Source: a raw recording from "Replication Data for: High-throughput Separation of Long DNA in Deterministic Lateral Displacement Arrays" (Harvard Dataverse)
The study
The authors push purified, dye-stained DNA through PDMS micropillar arrays that sort by deterministic lateral displacement: each pillar row is slightly shifted, so objects above a critical size are moved sideways while smaller ones follow the flow. They test how DNA length, concentration and flow speed affect sideways position.

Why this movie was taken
It is one of many recordings made at different pressures, DNA lengths and concentrations to measure where DNA lies across the channel. There are no cells or enzymes. Phage lambda DNA (48.5 kbp, 6 µg/mL, 5x Tris-EDTA with 3% beta-mercaptoethanol, plus Pluronic) is filmed at the array outlet at 10 mbar, mean gap speed about 170 µm/s. Sample enters along one side next to DNA-free buffer; flow is inferred to run bottom to top. Grey is widefield fluorescence of YOYO-stained DNA; pillars (pitch about 18 µm, gaps 2.8 µm, row shift 1/50) are unstained. 10x, 1.6 µm/pixel; 220 consecutive frames 101.7 ms apart, 48.84 to 71.12 s of a 120 s recording, 100 ms exposure. DNA moves over half a pitch per frame, so it blurs and apparent pattern motion may be aliased. Flow start time is unknown.

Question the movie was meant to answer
Where across the array width does the DNA leave at this pressure and concentration, and is that position steady over time?

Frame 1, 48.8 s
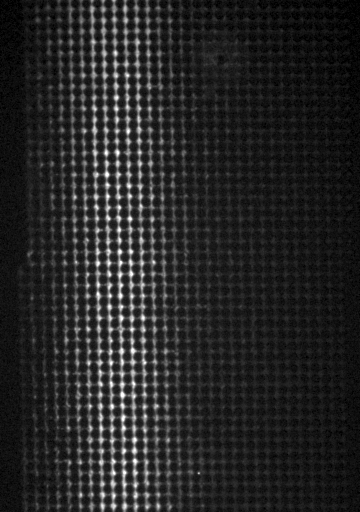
The system is a dilute solution of phage lambda DNA carried by pressure-driven flow through PDMS pillars. Each 48.5 kbp molecule is a flexible coil, from other work about 0.7 µm in radius of gyration, and YOYO between its base pairs makes it fluoresce. The usual empirical formula for rigid spheres (PMC7770818) puts this array's critical diameter near 0.6 µm. A relaxed coil should therefore be bumped sideways at each row, while a coil stretched by shear in the 2.8 µm gaps may act smaller and follow the flow. The recording tests where this balance puts lambda DNA at the outlet, and whether that position holds.

At this moment DNA already fills a band several lanes wide, off-centre but clear of the nearer side wall. It fades gradually toward the far wall, but on the near-wall side the signal falls by more than a third between two neighbouring lanes before tapering off. The molecules are thus spread over a range of sideways positions with one fairly sharp edge. The lanes lean with the pillar columns, shifting by about one pitch along the field, and both the brightest lanes and the sharp edge stay between the same columns all the way. Coils following the flow would slip out of their columns, so this already favours displacement for much of the DNA. DNA signal is strongest at the junctions between four pillars, where the space is wider and flow probably slower. The far lanes carry only faint signal, perhaps little DNA or scattered light.

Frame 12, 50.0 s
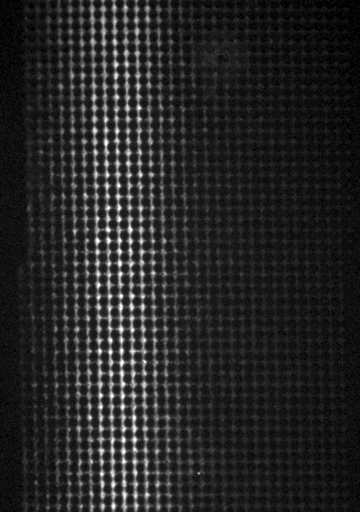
Lambda DNA keeps leaving the array at the same sideways position, and this steadiness belongs to the flow rather than to still molecules. Brightness fluctuations travel along the lanes in the inferred flow direction at about 38 µm/s, in the main band as well as on its flanks, so coils pass a little over two rows in this interval. Yet the same lanes stay brightest and the flanks fall off over the same distance, so incoming coils are apparently being bumped, or let through, in the same proportions as those they replaced.

Individual junctions brighten and dim between frames with no lasting trend. Because these changes move downstream with the flow, they mostly reflect how many coils are passing rather than camera noise.

In the outermost lane beside the near wall, a small brighter patch of DNA advances about four pitches in the same direction, at 60 to 70 µm/s. It outruns the DNA of the main band, so nothing here suggests drag from the wall. Just over a second cannot exclude slower drift.

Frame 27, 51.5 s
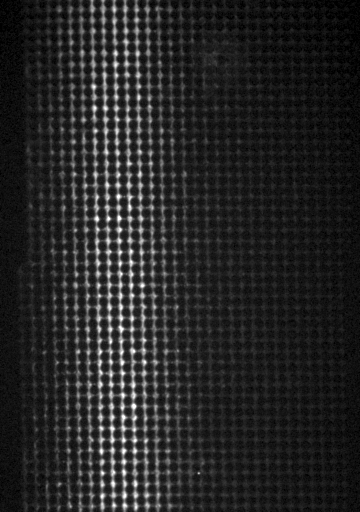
Lambda DNA still leaves over the same sideways range, with the same brightest lanes and no widening on either flank. Incoming coils are therefore still being bumped or let through in similar proportions. The changes in individual junctions come and go, most likely because the number of passing coils varies. No bands of concentrated DNA visibly travel through the array, and no junction fills up progressively. This fits coils that seldom overlap: from lambda's known size, overlap should begin at tens of µg/mL or more (related work implies about 100 µg/mL, PMC10893274), above the 6 µg/mL used here.

The DNA patch beside the near wall advances by about five more pitches, again near 60 µm/s, roughly one and a half times the pace of the main band. It leaves slower points strung out behind it, so it was probably several coils or a loosening clump, carried by locally fast flow in the outermost lane. By contrast, a tiny bright point beyond the far flank stays fixed; it may be stuck material or a camera defect.

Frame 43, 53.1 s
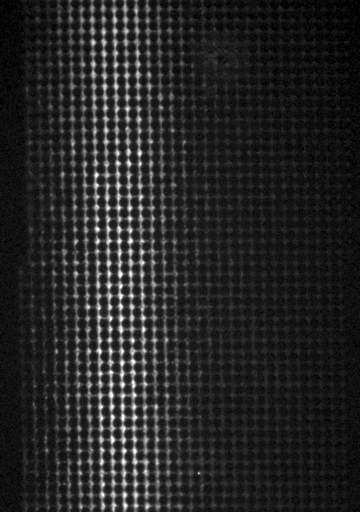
Lambda DNA keeps leaving over the same sideways range, with the same brightest lanes and flanks, so nothing has visibly shifted in the sorting. Junctions flicker without trend, and no concentrated bands pass through.

Stable lanes do not mean relaxed coils. Taking the stated speed and gap, shear near the pillars should be around 100 per second, while dilute lambda DNA in water is known to relax in roughly a tenth of a second. Coils are therefore probably stretched in each gap. The DNA advances at about 38 µm/s from row to row, so a coil reaches the next gap nearly half a second later and has probably recoiled for the most part. A longer relaxation time, 1.43 s, has been used for lambda DNA in more concentrated solutions (PMC10893274), so full recoil is not certain. Individual shapes are lost to blur, but this repeated cycle could give a constant average effective size.

Diffusion cannot be what widens the band here. At about 0.5 µm²/s, known for lambda coils, a molecule wanders only about 5 µm while crossing the field, roughly a quarter of a pitch. The spread was probably set upstream, by the width of the inlet stream and differing displacement histories.

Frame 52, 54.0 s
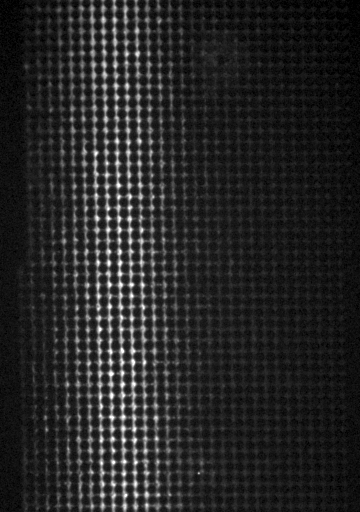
Lambda DNA keeps leaving over the same sideways range, with the same brightest lanes and no spread on either flank. Over this 0.9 s, coils have moved on by about two rows without visibly changing the balance between being bumped and following the flow. Brightening at individual junctions reverses from moment to moment, so it probably reflects how many coils are passing. No lane darkens or accumulates signal, giving no sign that DNA is clogging a gap.

The DNA's pace of about 38 µm/s does not conflict with the stated 170 µm/s. That figure applies inside the gaps; where flow spreads into the wider junctions it must slow, so even a freely carried coil averages much less from row to row. Coils therefore spend most of each row in the slower junctions, which is also where a stretched coil can recoil before the next squeeze, although shapes cannot be resolved here.

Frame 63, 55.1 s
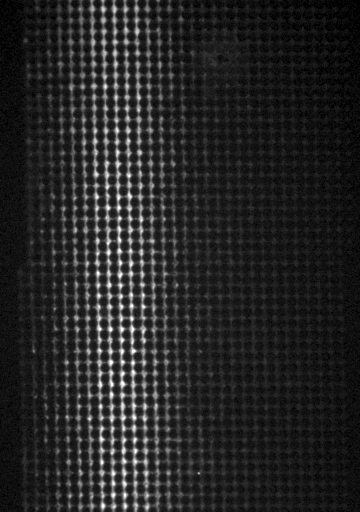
Lambda DNA keeps leaving over the same sideways range: the brightest lanes and both flanks hold while individual junctions flicker without trend, so the sorting balance has not visibly changed.

The array geometry sets what this field can reveal. About 46 rows are visible and each shifts by 1/50 of a pitch, so fully bumped coils should stay in their columns and drift about 0.9 pitch, while coils following the flow should keep, on average, a straight course and slip by nearly one column. The band stays with its columns to within about 0.2 pitch along the field, and its sharp near-wall edge is not smeared. Most of its DNA is therefore probably being bumped here, though a minority may follow the flow; this assumes that the fluid itself runs parallel to the walls. The outlet position must still reflect displacement accumulated far upstream.

Beside the near wall, a DNA patch advances about two and a half pitches, roughly 40 µm/s, the same pace as the main band, so it shows no drag. Farther downstream, in the second lane from the wall, a bright DNA point settles at one junction and stays there for the last 0.7 s while other DNA streams on. DNA can evidently be held briefly by a pillar or in the slow fluid behind it.

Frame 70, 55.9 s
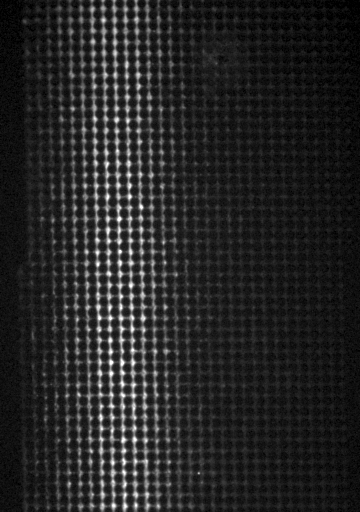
Lambda DNA keeps leaving over the same sideways range, with the brightest lanes and both flanks unchanged and no gap filling up, so the balance between bumping and following the flow has not visibly shifted.

DNA signal also links neighbouring lanes through the spaces between successive rows, more weakly than along the flow. Little net flow should cross there, since only about one fiftieth of each gap's stream changes lane per row. The links' brightness persists for about a second, while that of the junctions changes within about 0.3 s, so they probably hold coils lingering in slow fluid between successive pillars. In square pillar arrays from other work, stagnation zones form in just that place (PMC10893274). Optical blur from the bright lanes could contribute, but the links are not evidence of rapid lane switching.

Beside the near wall, a compact DNA patch moves about one and a half pitches, roughly 35 µm/s, close to the pace of the main band, so it is being carried rather than dragged. The bright point near the wall farther downstream has meanwhile not moved from its junction, for well over a second in total. It may be a coil or clump hooked on a pillar.

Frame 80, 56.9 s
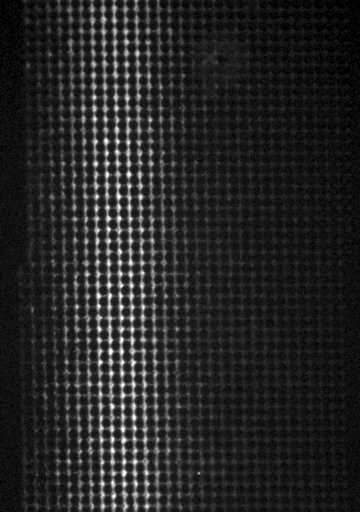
Lambda DNA keeps leaving over the same sideways range. The brightest lanes and both flanks hold, and junctions only flicker, so the balance between bumping and following the flow has not visibly changed.

The compact DNA patch beside the near wall keeps moving in the flow direction. It covers a little over two pitches in small successive steps, roughly 45 µm/s, so it has not been captured by the wall. Such short steps also make aliasing an unlikely explanation. The DNA point held farther downstream comes free during this interval and moves on, so its capture was temporary.

The main band's pace can be compared with the fluid's. If the pillars are round, spreading the 170 µm/s gap flow over the whole open space gives a mean fluid speed near 60 µm/s, while the DNA averages about 38 µm/s, or nearly half a second per row. The difference probably comes from coils that spend time in slow fluid behind pillars or near the floor and ceiling. Such a pace leaves many coils time to recoil before the next squeeze, which would favour bumping, though their shapes remain unresolved.

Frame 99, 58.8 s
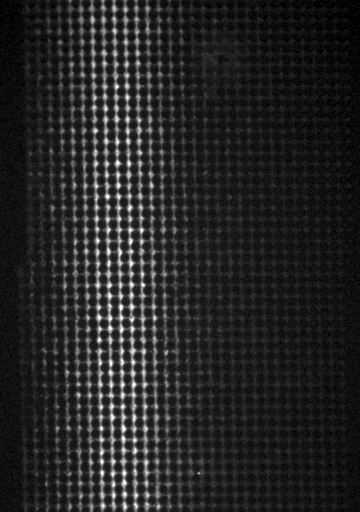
Lambda DNA keeps leaving over the same sideways range: the brightest lanes and both flanks hold, and individual junctions flicker without trend. The balance between bumping and following the flow shows no visible change, and no gap fills with DNA.

The pace of the DNA also decides how this steadiness should be read. At about 38 µm/s, coils cover roughly four pitches in this interval. Crossing all 46 rows would take around 21 s, so the 10 s since the first frame have replaced only about half of the DNA in view. A change in sorting upstream would still reach this outlet only after a delay.

The compact patch beside the near wall slows to about 25 µm/s as it nears the place where the array's edge steps inward, and it separates into two bright points. It was therefore at least two pieces of DNA travelling together, either neighbouring coils or a clump coming apart, rather than one coil.

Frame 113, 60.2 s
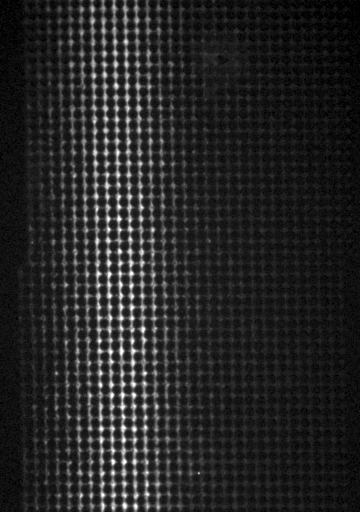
Lambda DNA keeps leaving over the same sideways range. The brightest lanes and both flanks hold, so the balance between bumping and following the flow has not visibly changed, and no gap fills.

The DNA is grainier in the flanks than in the core. Toward the near wall, lanes carry separate bright points, and their junctions vary by 25 to 40% over time, against 11 to 13% in the central lanes. Coil numbers could explain this, because the variance rises roughly in step with the mean, as it does when objects are counted at random. At 6 µg/mL there is about one lambda molecule per 9 µm³, so the open space around one pillar would hold roughly 16 coils per micrometre of channel depth if the sample were undiluted. Central junctions therefore probably average over many coils, whereas each flank junction holds fewer and varies more in proportion. Some brighter flank points could instead be clumps, which blur prevents me from excluding.

The two DNA points beside the near wall part company where the edge steps inward: the leading one passes it and speeds up, while the other lags behind.

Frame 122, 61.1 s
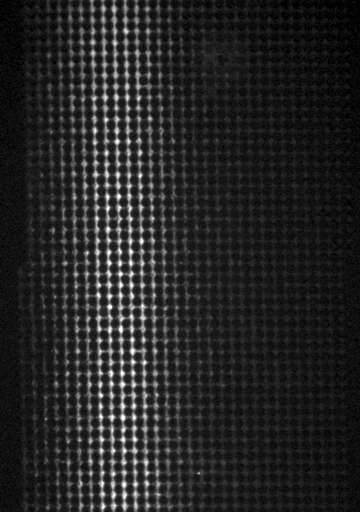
Lambda DNA keeps leaving over the same sideways range. The brightest lanes and both flanks hold, no gap fills, and the balance between bumping and following the flow has not visibly changed.

By the end of the interval, one lane beside the near wall carries a row of DNA points strung across about six pitches, roughly 110 µm. A single moving coil cannot have drawn it: at about 40 µm/s, a coil travels only some 4 µm during one exposure. Nor can one stretched molecule span it, since YOYO-stained lambda DNA is known to be only about 20 µm long at full extension. The row is therefore more likely several coils or small clumps following one another by chance in a sparse lane, or perhaps fragments of a loosened clump. A strand of at least five joined molecules is possible but less likely. It has not yet been visible long enough to show whether it travels as a unit.

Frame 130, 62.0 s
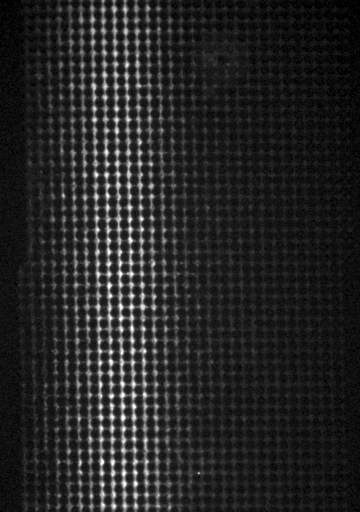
Lambda DNA keeps leaving over the same sideways range. The brightest lanes and both flanks hold and no gap fills, so the balance between bumping and following the flow has not visibly changed.

The row of DNA points beside the near wall still spans about six pitches after advancing a little over one pitch in the flow direction, roughly 25 µm/s. That is about two thirds of the main band's pace, and slower than the same DNA moved a second earlier. Because DNA in this lane normally keeps pace with the band, the row is probably being held back for a moment by contact with pillars or by slow fluid behind them, rather than by drag from the wall.

Keeping its length makes a chance line-up of unrelated coils less certain, but does not prove a joined strand: separate coils following the same lane would also keep their spacing on average. A loose aggregate dragging past pillars remains possible. Either way, this slow DNA is confined to the sparse near-wall lanes and has no visible effect on the main band.

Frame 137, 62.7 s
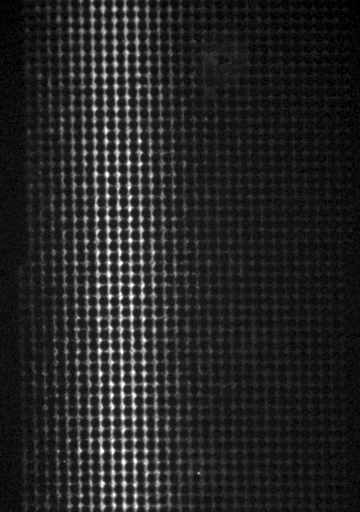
Lambda DNA keeps leaving over the same sideways range. The brightest lanes and both flanks hold, and junctions only flicker, so the balance between bumping and following the flow has not visibly changed.

That steadiness now carries more weight. Nearly 14 s have passed since the first frame, about two thirds of the time a typical coil needs to cross the visible rows at 38 µm/s. Most DNA first in view has therefore probably left, and its replacements occupy the same lanes. Coils in slow fluid behind pillars or near the floor and ceiling would take longer.

The row of DNA points beside the near wall is losing its identity. Its leading end advances about one pitch, again at 25 to 30 µm/s, but the trailing points no longer stand out as a continuous line. This weakens my reading that it moves as a unit, and favours separate coils or a loosening aggregate over a joined strand, although trailing DNA may simply have moved out of focus.

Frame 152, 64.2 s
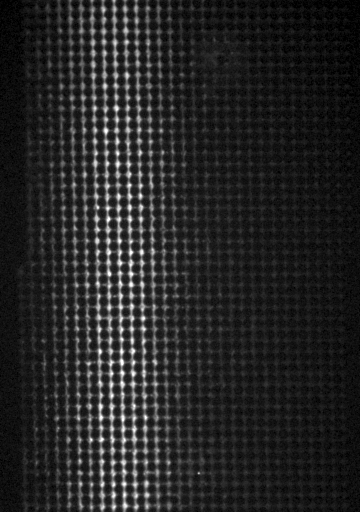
Lambda DNA keeps leaving over the same sideways range: the brightest lanes and both flanks hold, individual junctions only flicker, and no gap fills. The balance between bumping and following the flow has therefore not visibly changed.

The lanes do dim toward the downstream end of the field, as they have throughout. In steady flow through a uniform array, DNA should not become scarcer downstream, and the dimming lanes do not broaden to compensate. The faint far lanes dim there too, so uneven illumination is the likeliest reason. YOYO bleaching during the roughly 21 s of exposure as coils cross could add to it, although the beta-mercaptoethanol is known to slow bleaching. Brightness along a lane is therefore a poor measure of DNA amount here, while the band's sideways position is less affected.

Beside the near wall, the leading DNA of the former row almost stops at one junction for about a second before moving on, and the DNA behind it catches up. A joined strand should have halted together, so this further favours separate coils or a loosening aggregate that catch on pillars one by one.

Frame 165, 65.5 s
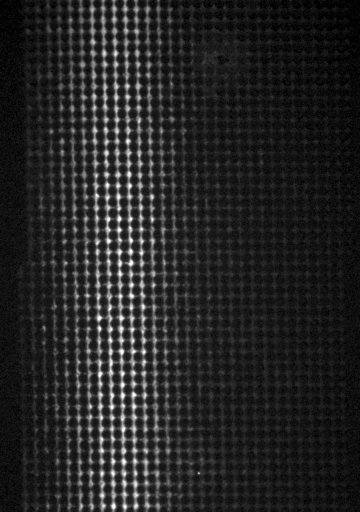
Lambda DNA keeps leaving over the same sideways range. The brightest lanes and both flanks hold, junctions only flicker and no gap fills, so the balance between bumping and following the flow has not visibly changed.

The lean of the lanes gives that position a direction. Followed downstream, they tilt toward the near wall, so bumped coils should be carried that way. If the sample entered on the far side, so much DNA lying nearer this wall would mean strong displacement upstream. Because the band still stops short of piling up at the wall, the coils may be only partly displaced, or the array too short to carry all of them across. The inlet side is not visible, so this remains conditional.

Beside the near wall, the DNA that had paused travels on as a few close bright points without reforming a long row, so the interpretation as a joined strand gains no support.

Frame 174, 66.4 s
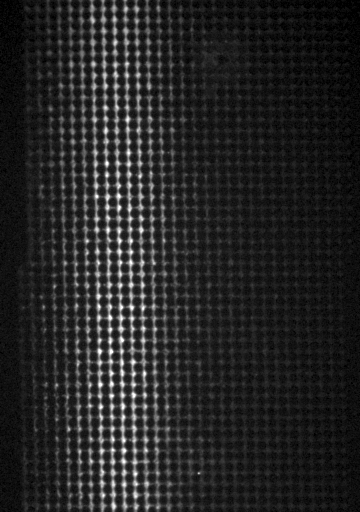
Lambda DNA keeps leaving over the same sideways range. The brightest lanes and both flanks hold, individual junctions only flicker and no gap fills, so the balance between bumping and following the flow has not visibly changed.

The array's near edge explains why DNA there travels so unevenly. About midway along the field, the faintly lit edge steps inward by about one pitch, as though the outermost lane ends there. Leaning columns must eventually meet a straight wall, here about once per 50 rows. The fluid squeezed from that narrowing lane must cross inward. DNA fits this: in the ending lane it creeps at roughly 25 µm/s, whereas in the lane that becomes outermost just beyond the step it runs at about 60 µm/s, faster than the main band's 38. A few points two lanes in from the edge, just upstream of the step, advance two pitches or slightly more at about the band's own pace, so the disturbance is narrow. From other work, such edges can disrupt sorting locally (PMC7770818); the main band lies several lanes away and shows no visible disturbance.

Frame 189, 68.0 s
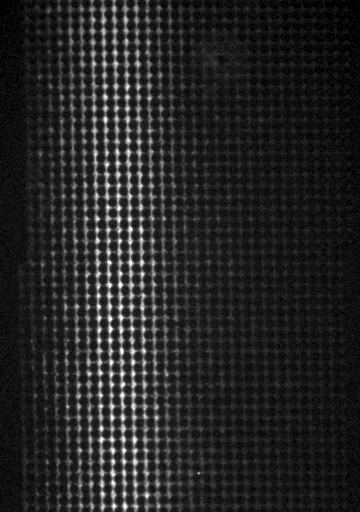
Lambda DNA keeps leaving over the same sideways range. The brightest lanes and both flanks hold and no gap fills, so the balance between bumping and following the flow has not visibly changed; junction flicker still reverses from moment to moment.

Shear makes a flexible coil's effective size depend on flow speed, so a steady speed is the simplest cause of a steady position. The DNA supports this: its pace in the main band has stayed near 38 µm/s, within a few percent, since the first frame. Whether the displacement would also tolerate small speed changes cannot be tested at one constant pressure, and because displacement accumulates over many upstream rows, brief fluctuations would probably be averaged out anyway.

Beside the near wall, no DNA builds up where the outermost lane seems to end. One faint DNA point in that lane creeps about two pitches toward the end at roughly 22 µm/s, well below the band's pace. This slow approach fits fluid that is being squeezed inward ahead of the step, although little DNA reaches that edge.

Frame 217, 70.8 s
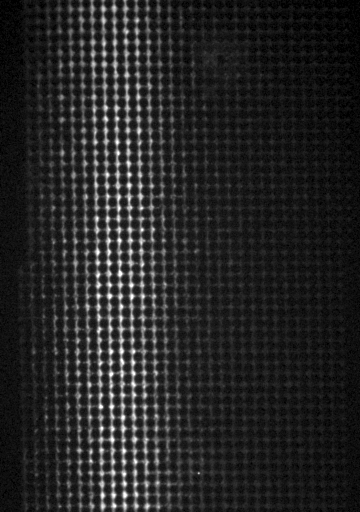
Lambda DNA keeps leaving over the same sideways range. The brightest lanes and both flanks hold and no gap fills, so the balance between bumping and following the flow has not visibly changed.

The core of the band lies roughly eight to nine pitches, about 150 µm, from the near wall, in an array about thirty lanes wide. In the 22 s since the first frame, coils at 38 µm/s would cover about 47 rows, so the visible array has probably refilled about once, while the band's centre moved by less than a tenth of a lane. That answers the steadiness question only for this time span; a slower drift over minutes remains possible.

The faint DNA point in the outermost lane almost stops just before the lane ends, then disappears at about 69.6 s without DNA collecting there, so it may have crossed inward.

Isolated DNA points also come and go on the far flank, away from any wall. This supports low coil numbers as a cause of the grainy flanks, since wall contact cannot explain it there, although occasional clumps still could.

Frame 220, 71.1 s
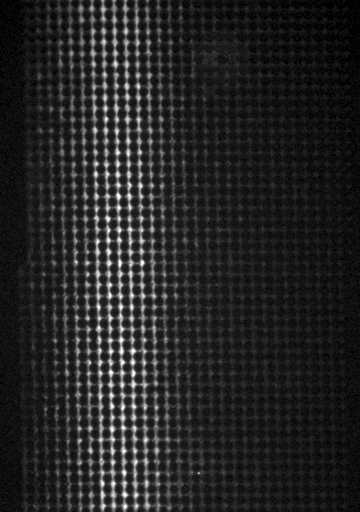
Lambda DNA ends the movie leaving over the same sideways range, with the core about eight pitches from the near wall, both flanks unchanged and no gap filling. At 38 µm/s, coils advance only about two thirds of a row in 0.3 s, so many have not even passed one gap. This interval alone therefore says little about sorting. The steadiness rests on the whole 22 s.

A few DNA links between neighbouring lanes, in the core and on the far flank, stay brighter than those around them and keep their place while the junctions flicker. Coils carried by the main stream would have moved on, so these links probably mark DNA lingering in slow fluid between successive pillars or hooked on a pillar surface. Link brightness has generally faded and returned over a second or two during the recording, which fits temporary residence better than permanent sticking, though a few links that stayed bright all along could mark local pillar irregularities. The lanes beyond show no visible disturbance, so any held DNA is not noticeably altering the flow.

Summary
Pressure-driven flow carries lambda DNA coils through the pillars. Coils that behave as larger than the critical size, about 0.6 µm by the rigid-sphere formula, are bumped sideways at each row; those that behave as smaller follow the flow. Shear in the gaps can stretch a coil and recoil can restore it, so its effective size probably depends on speed, although blur hides individual shapes.

From 48.8 to 71.1 s, DNA left in one band: about five bright lanes, with a sharp edge and a fading flank toward the near wall and a gradual flank on the other side. Brightness fluctuations moved along the lanes at a steady 38 µm/s or so, confirming the inferred flow direction, so the DNA in view was replaced about once. No sideways shift, widening or clogging appeared. The band stayed with its leaning columns to within about 0.2 pitch, where flow-following coils should slip about 0.9, so most of its DNA is probably being bumped; a minority may not be. Sparse DNA beside the near wall moved less evenly: it crept at roughly 25 µm/s where the outermost lane ends and ran at about 60 µm/s just beyond that step. Single DNA points were also held at a junction for one to two seconds and then released (about 54.5–56 s and 62.7–64 s).

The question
Within this field the answer is clear. The band's core lies about eight to nine pitches (150 µm) from the near wall, roughly a quarter to a third of the way across an array about thirty lanes wide. Its centre moved by less than a tenth of a lane in 22 s, and the pace of the DNA stayed within a few percent.

The movie does not show how far DNA was displaced, because the inlet side is not visible. Sister recordings help: DNA lies near mid-array at 20 mbar, farther over at 200 mbar (concentration inferred) and against the far wall at 2000 mbar. This fits a sample entering on the far side and being displaced less as speed rises. Drift over minutes, flow start-up and dependence on concentration need other recordings. Uneven light also limits estimates of DNA amount.

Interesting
1. DNA beside the near wall slowed, split and sped up around the place where the outermost lane ends, and a loose row about 110 µm long (61–63 s) broke up into separately moving points. The speed change is well supported; whether the points are single coils or clumps is not known. Tracer beads, shorter exposures at higher magnification, and filtered DNA would help separate these.

2. DNA is grainier in the flanks than in the core: junctions vary by 25–40% near the wall against 11–13% in the core, and variance rises roughly with the mean. Low coil numbers probably explain this; clumps or mixed molecule sizes remain possible. Repeat the comparison across dilutions, and run collected flank and core DNA on a pulsed-field gel.

3. DNA signal in the links between lanes persisted for about a second, against 0.3 s at the junctions. DNA probably lingers in slow fluid between successive pillars, where stagnation zones are known in square arrays (PMC10893274), or hooks on pillars, and this may partly explain why it moves more slowly than the estimated mean fluid speed of 60 µm/s. Confidence is moderate; permanent sticking is not shown. Flush with DNA-free buffer, vary Pluronic, and see whether the signal remains.

